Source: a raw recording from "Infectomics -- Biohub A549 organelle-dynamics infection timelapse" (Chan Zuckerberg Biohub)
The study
The archive films live A549 human lung adenocarcinoma cells carrying fluorescent reporters, in 3D over time on a combined label-free and light-sheet microscope, uninfected or infected with Zika or dengue virus. With this marker there are 45 dengue fields in five wells and 9 uninfected fields in one well. Fields of one well can overlap, so they are not independent replicates.

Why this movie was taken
It is one recording of that collection, not chosen for what it shows. Dengue virus was given at MOI 5. Left, fluorescence: green, TOMM20 (mitochondria); magenta, pAL40, a viral infection reporter. From general knowledge, not the record, flavivirus sensors of this kind are anchored in the endoplasmic reticulum and move into the nucleus once the viral protease cuts them. Right, label-free phase of the same field, one plane. 67 frames, 30 min apart, from 4 h to 37 h after infection (taking the archive's hours post perturbation as the first frame); 0.227 µm per pixel. Fluorescence is a projection that may not span the whole cell depth, shown with gamma 0.7; the brightest parts can saturate. Bleaching, drift and focus are uncorrected.

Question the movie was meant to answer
What happens over time to the mitochondria, the reporter signal and the appearance of cells given dengue virus?

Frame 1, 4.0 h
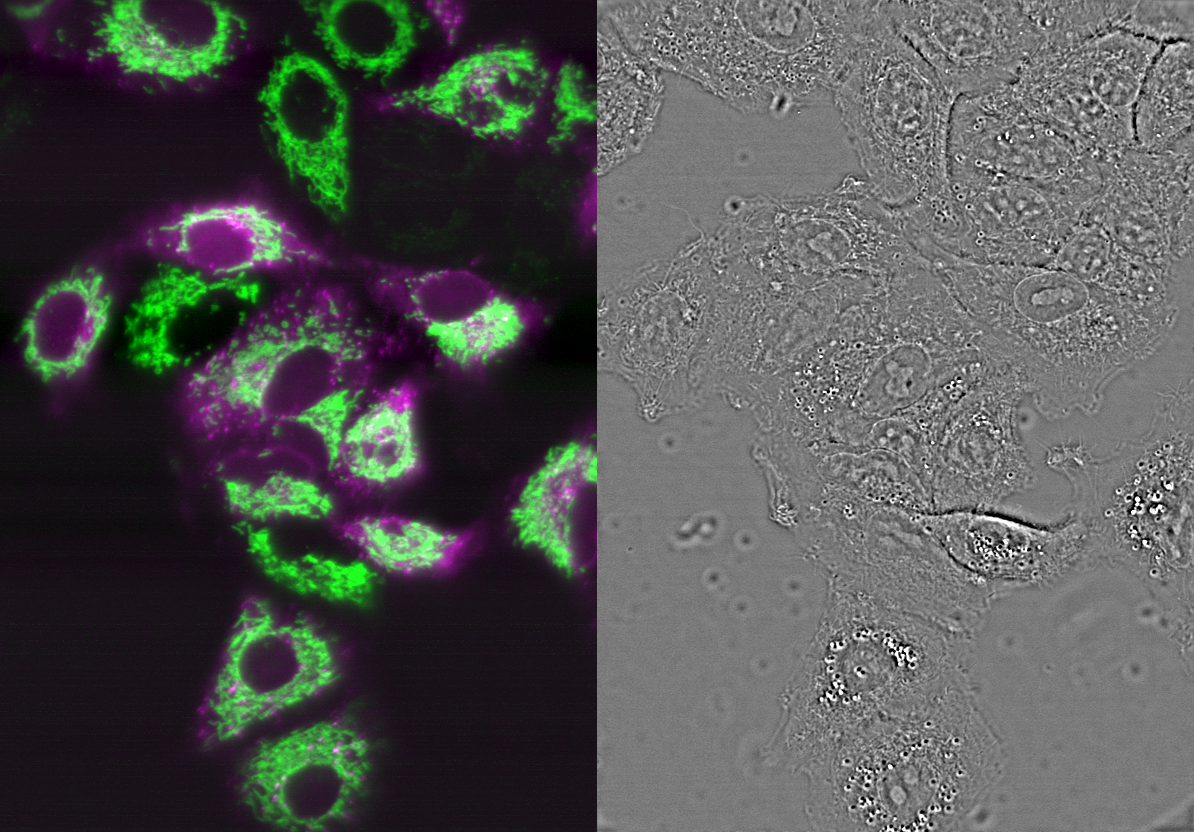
These A549 lung epithelial cells carry TOMM20, an outer-membrane import receptor that outlines the mitochondria, and most also carry a viral reporter, probably tethered to the ER until dengue's NS2B-NS3 protease cuts it and frees a fragment to enter the nucleus. Dengue is known to enter by endocytosis, translate its genome on the ER and build replication sites in ER membranes. In other work its proteins have both elongated mitochondria and cleaved fusion proteins, so the network could shift either way, and the movie asks which changes accompany reporter activation.

At 4 h the cells look healthy. They are spread in contact with one another, with intact nuclei and clear nucleoli, and mitochondria crowd around the nuclei as tubular networks. One large, flat cell already has short, scattered mitochondria, some ring-like, so networks vary before infection could easily explain it. Reporter level also varies: some cells show almost none, and several cells at upper right barely express TOMM20. In a few cells weak reporter signal overlies the nucleus; this early it is probably baseline leak, or ER above and below the nucleus in the projection, rather than cleavage. Refractile droplets, probably lipid droplets or vesicles, ring the nuclei of some cells.

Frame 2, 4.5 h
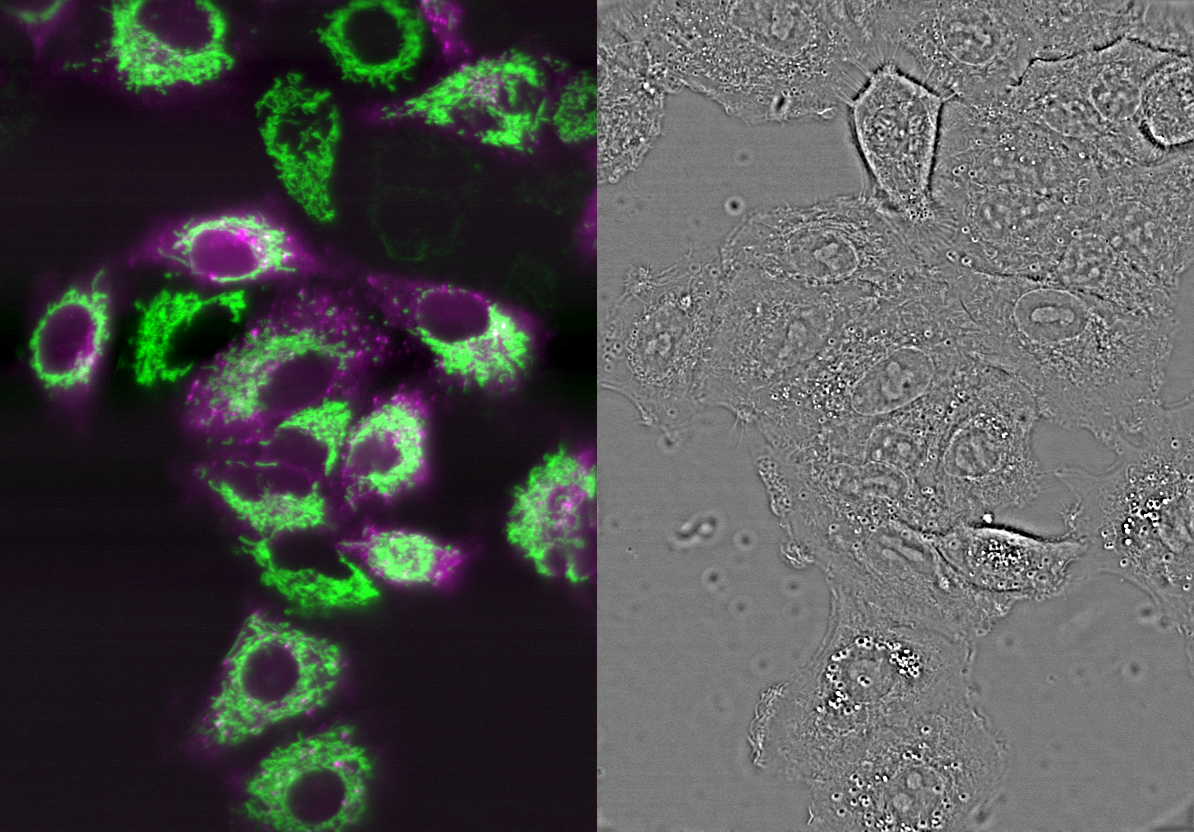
The cells are mainly changing shape and adhesion, with no clear step in reporter activation. One cell near the top has pulled in its margins and thickened, leaving fine retraction fibres to its neighbours. Its mitochondria now lie across the area where the nucleus had left a clear hole, as expected when a flat cell gains height in a projection. This could be rounding before mitosis or simple contraction; no condensed chromosomes are visible, so later frames must decide.

A second cell, at the upper right edge beside the dim-TOMM20 group, also draws in. It gains a thick rim and its mitochondria pack into a smaller, denser patch, so it too could be contracting or preparing to divide. A compact reporter-bearing cell in the central cluster does the reverse: it spreads, so its mitochondria shift from over the nucleus to one side and expose it. Such remodelling of actin and adhesions is ordinary in A549 cells and need not involve dengue.

Tubular networks persist, and nuclear reporter haze stays about as weak as before, giving no sign of widespread protease cleavage yet.

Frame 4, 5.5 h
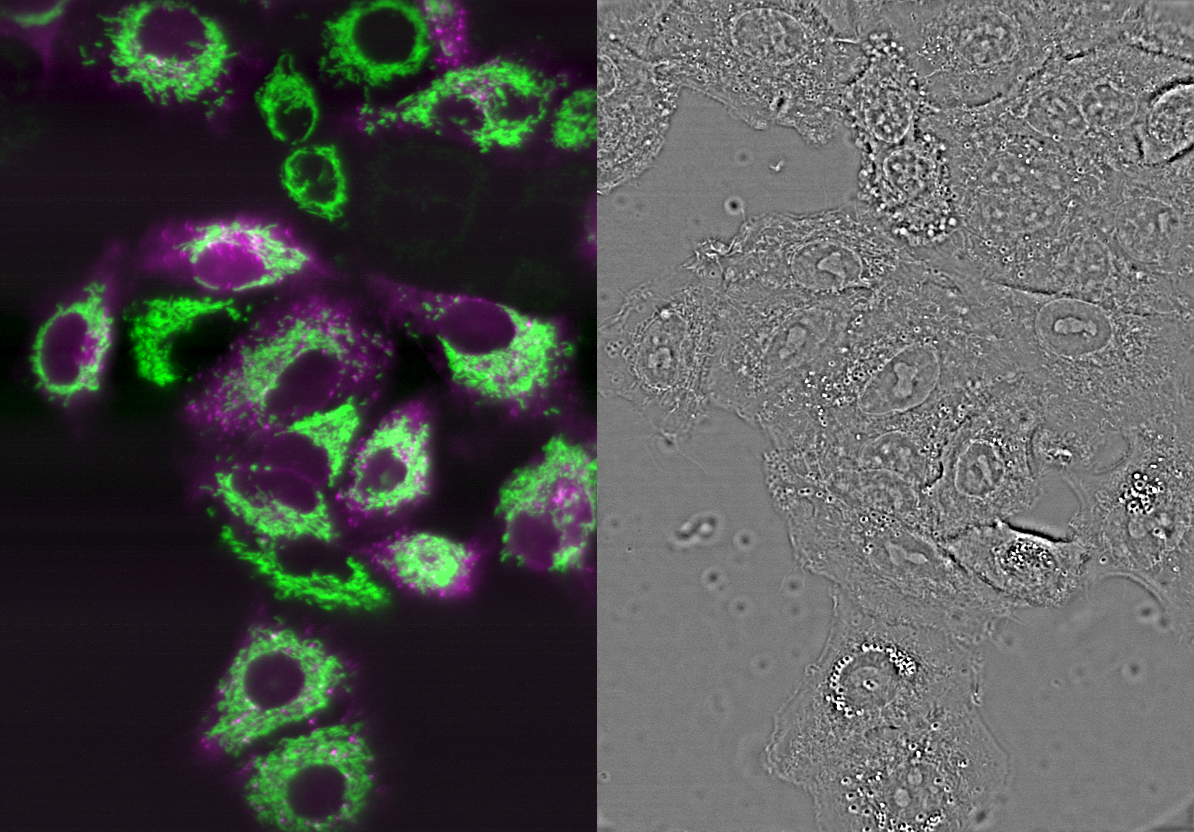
The cell that had drawn in its margins completes division, so its contraction was mitotic rounding rather than simple loss of spreading. By 5.0 h it has become two small round cells, and by 5.5 h the daughters are flattening, with beaded, bleb-like edges and nuclei visible again. Both inherit mitochondria, which go from compact clumps to rings around the new nuclei. In other cells, CDK1-driven Drp1 fission breaks up mitochondria to help share them out, and fusion rebuilds the network afterward; fission itself is not resolved here. Virus exposure has not stopped this cell cycling, but it carries little or no reporter, so its infection status is unknown.

In the droplet-rich cell at the right edge, the droplets gather into a compact cluster beside the nucleus, and the mitochondria clear from over it, probably through cytoskeletal transport and a change of shape. Elsewhere networks stay tubular, and nuclear reporter haze shows no clear rise, so cleavage is still not evident.

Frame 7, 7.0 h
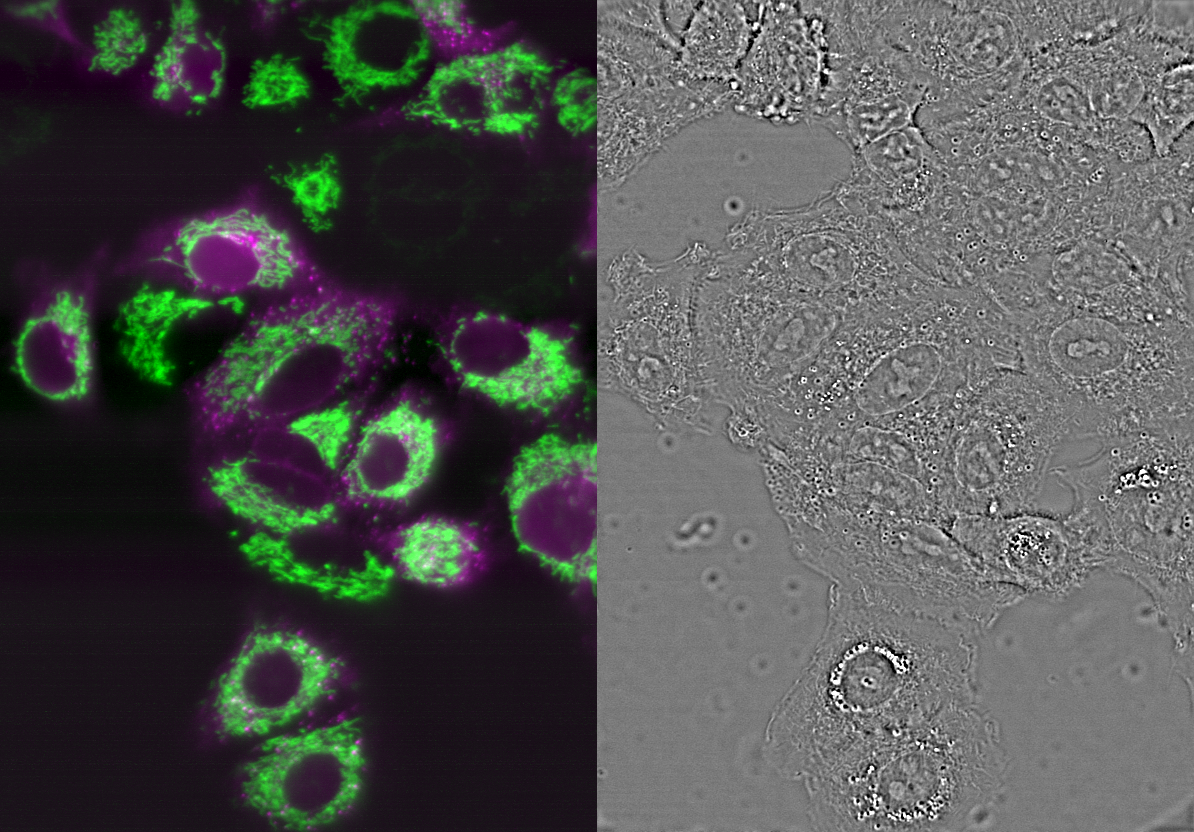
A second cell, at the upper left, goes through mitosis, and this one carries reporter. It rounds up by 6.0 h, is a compact sphere tethered by retraction fibres by 6.5 h, and by 7.0 h is two rough-edged daughters that each hold mitochondria. Reporter expression therefore does not prevent division, though it does not tell us whether the cell is infected.

The earlier daughters re-spread, and their mitochondria shift from rings around the nuclei to compact clusters beside them. Microtubule motors probably gather them there as the interphase array reforms.

The reporter gives a smoother nuclear disc in the reporter-rich cell below them, with a bright patch alongside, perhaps ER or Golgi. The right-edge cell's nucleus also shows clear reporter as mitochondria move off it. Both changes could come from flattening, so early protease cleavage is possible but unproven. Mitochondria stay tubular in both.

In the lowest cell, droplets draw in from the cytoplasm to ring the nucleus, probably by transport.

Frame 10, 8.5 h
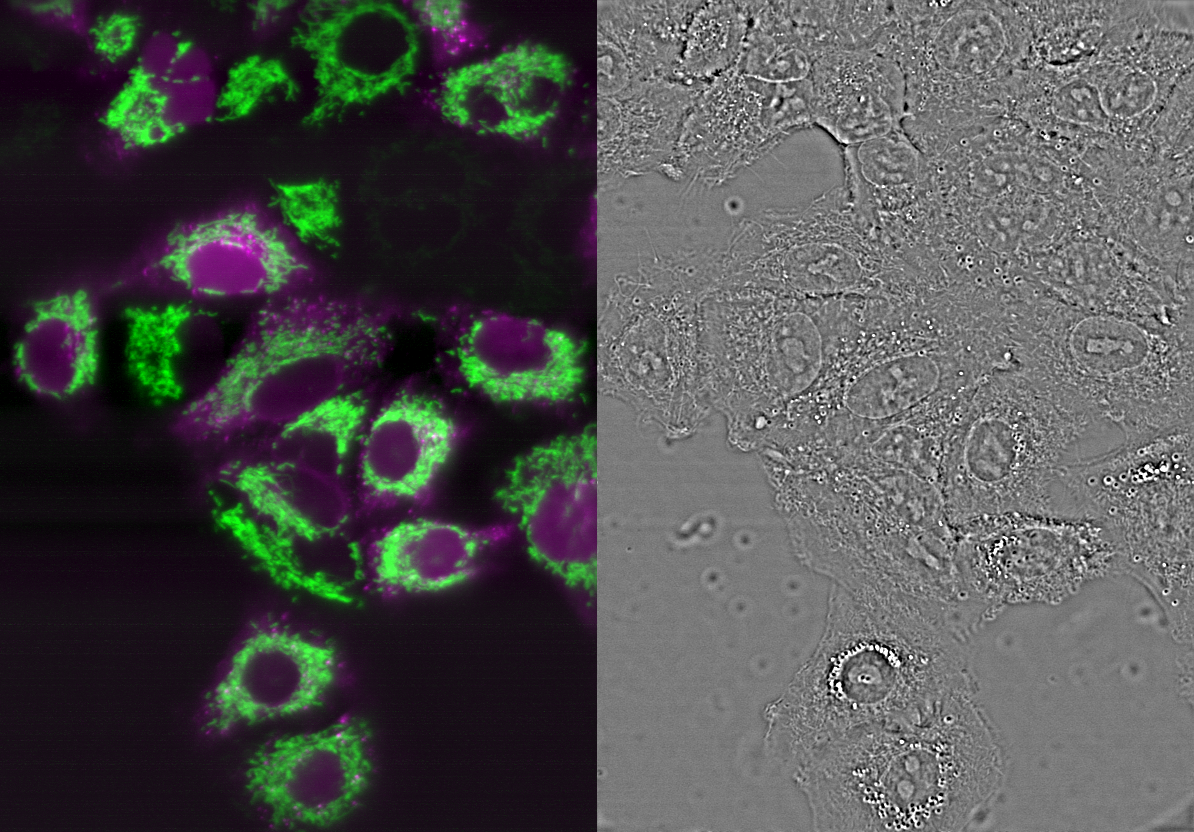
Reporter is now easier to read as nuclear in a few cells, though cleavage remains a suspicion. In the reporter-rich cell beneath the first daughters, it fills the nucleus evenly and rises there by roughly a fifth from 7.0 to 8.5 h, just drawing level with the mitochondria-rich cytoplasm around it. The nucleus of the cell on the right of the cluster also rises, and it too reaches the level of its surroundings. A freed fragment would do this, but so would baseline leakage or a change of cell shape. The right-edge nucleus also stays filled.

The second pair of daughters flattens and spreads into the neighbouring gap. Reporter fills the nuclear area there, crossed by a few mitochondria; reporter released before division, or trapped as the nuclear envelope reformed, could contribute.

The compact droplet-bearing cell at the lower right of the cluster spreads too, and its mitochondria open into a ring around a reporter-bearing nucleus.

The right-edge cell's droplet cluster loosens again, so that gathering was reversible. Mitochondria remain largely tubular, even beside the strongest nuclear signal, so no fragmentation or marked elongation accompanies it yet.

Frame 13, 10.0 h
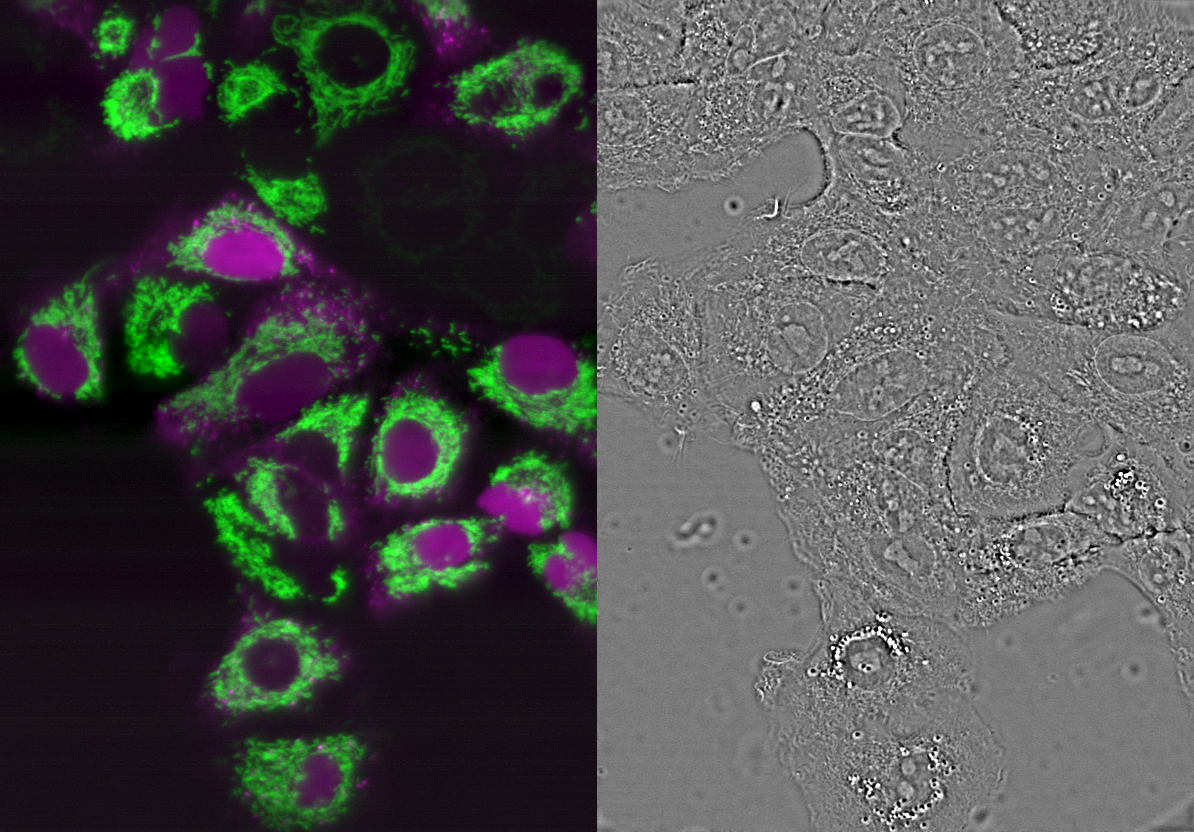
Reporter is now accumulating in nuclei, which strengthens the case for protease cleavage. Between 8.5 and 10.0 h the reporter-rich cell's nucleus brightens by about 1.6-fold while the signal around it falls by nearly a quarter, as expected if a tethered pool releases a fragment that is imported. The nucleus of the cell on the right of the cluster brightens by about 1.7-fold, with its mitochondria pushed to one side. A few nuclei, such as the large one at the top, stay dark. In three uninfected fields, all from one well, almost no nucleus exceeds its surroundings at this time, so leakage alone explains the rise poorly. In another study a reporter of the presumed design moved into nuclei from about 8 h after dengue infection [PMC9640912].

The droplet-rich right-edge cell divides: it is cleaving at 9.0 h, with reporter mixed through the cytoplasm, and by 9.5 h two daughters re-spread with reporter concentrating in their nuclei. Such quick recovery suggests a soluble, import-competent fragment, more than ER overlying the nucleus.

Mitochondria stay largely tubular, including in the brightest-nucleus cells; only scattered short ones appear at one cell's margin. One dim-TOMM20 cell thickens and turns granular, cause unknown.

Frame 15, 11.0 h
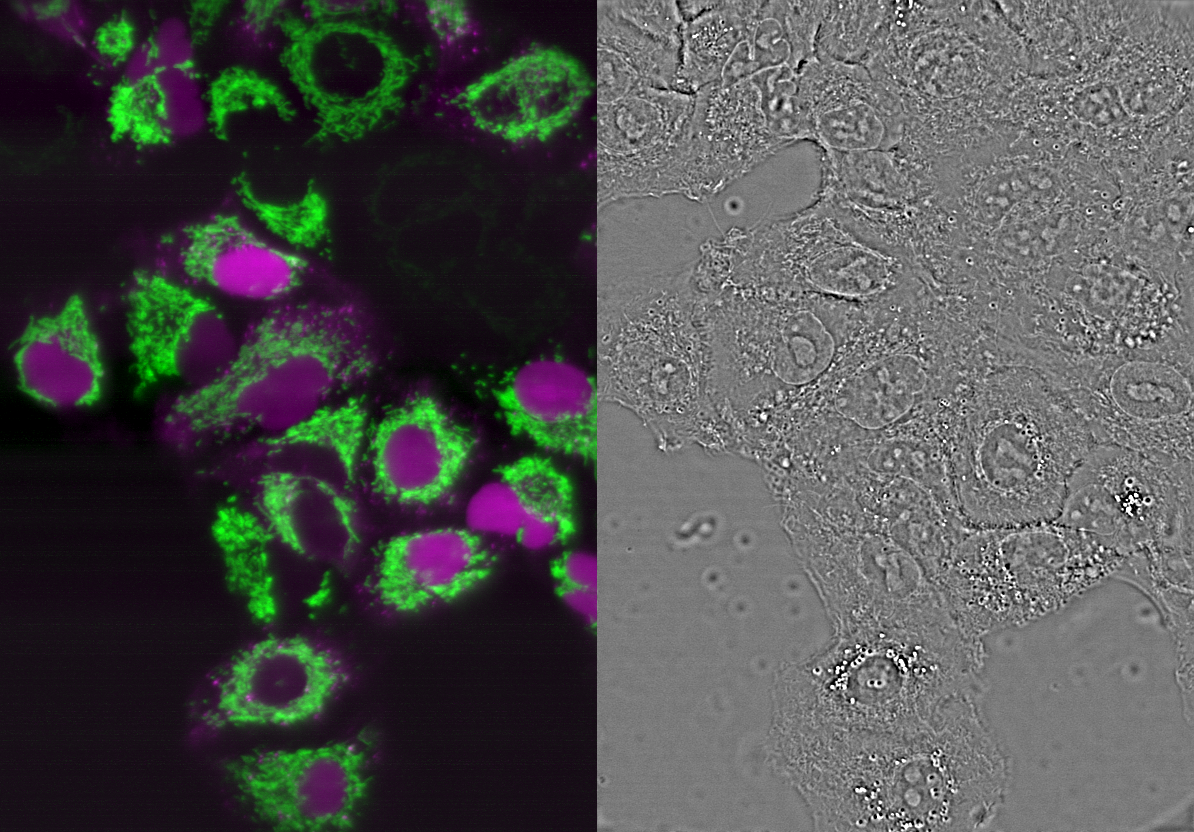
Nuclear reporter keeps rising in several cells at once, while the pool around the nuclei shrinks. From 10.0 to 11.0 h the nucleus gains about a fifth in the reporter-rich cell and over a third both in the cell with a ring of mitochondria near the cluster's centre and in the bright cell on the right of the cluster. In all three the perinuclear signal falls. A change of thickness would move both signals the same way, so release from a tethered pool followed by import fits better. Cells still differ in level, and the large, flat cell's nucleus remains weak at 10.0 h.

The left daughter of the droplet-rich cell finishes flattening. Its droplets compact into one cluster, and its mitochondria clear from a reporter-filled, apparently two-lobed nucleus, so the nuclear signal was not just overlying cytoplasm. The first, reporter-poor daughters also flatten, and their mitochondria become crescents beside dark nuclei.

The granular dim-TOMM20 cell thins again, exposing its nucleus and leaving vesicles along one side. Its thickening was therefore reversible and not early death. Networks stay largely tubular; the scattered short mitochondria near the right-hand cell become fewer, so no fragmentation is spreading.

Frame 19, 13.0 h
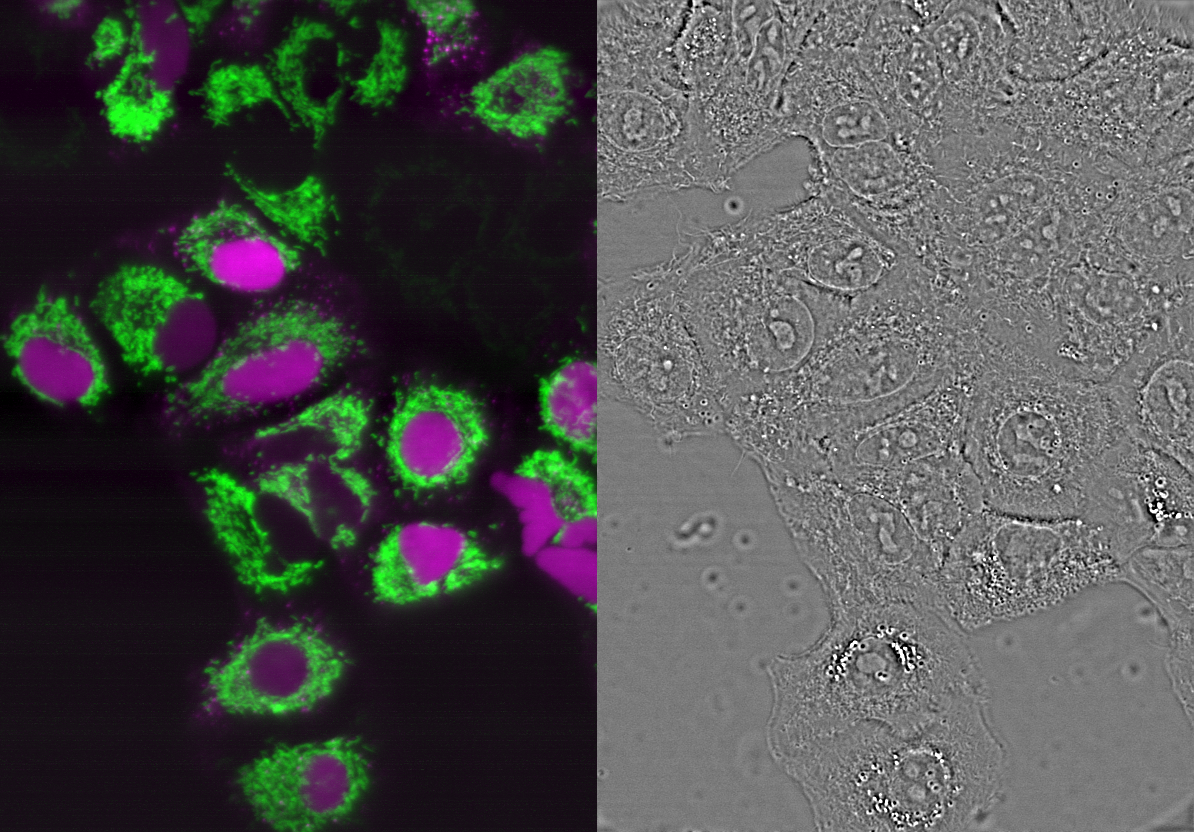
The large, reporter-poor cell at the top divides, while reporter keeps accumulating in some nuclei elsewhere. The dividing cell is a tight sphere at 11.5 h, and by 12.0 h it has become two daughters with mitochondria ringing dark nuclei. They flatten by 13.0 h, so virus exposure still has not halted cycling in such cells, infected or not.

The large, flat cell near the cluster's centre brightens stepwise in its nucleus, and the upper of the two lowest cells does so more weakly. Continued cleavage and import fit this staggered rise. The flat cell also becomes more compact, so added thickness may contribute.

The right-edge daughters now have angular, many-lobed, reporter-filled nuclei. Faulty chromosome segregation or envelope reassembly could cause this, as could squeezing by mitochondria and cytoskeleton; a viral cause is not shown. Mitochondria also indent the nucleus of the cell to their lower left. Networks remain largely tubular, including around the brightest nucleus.

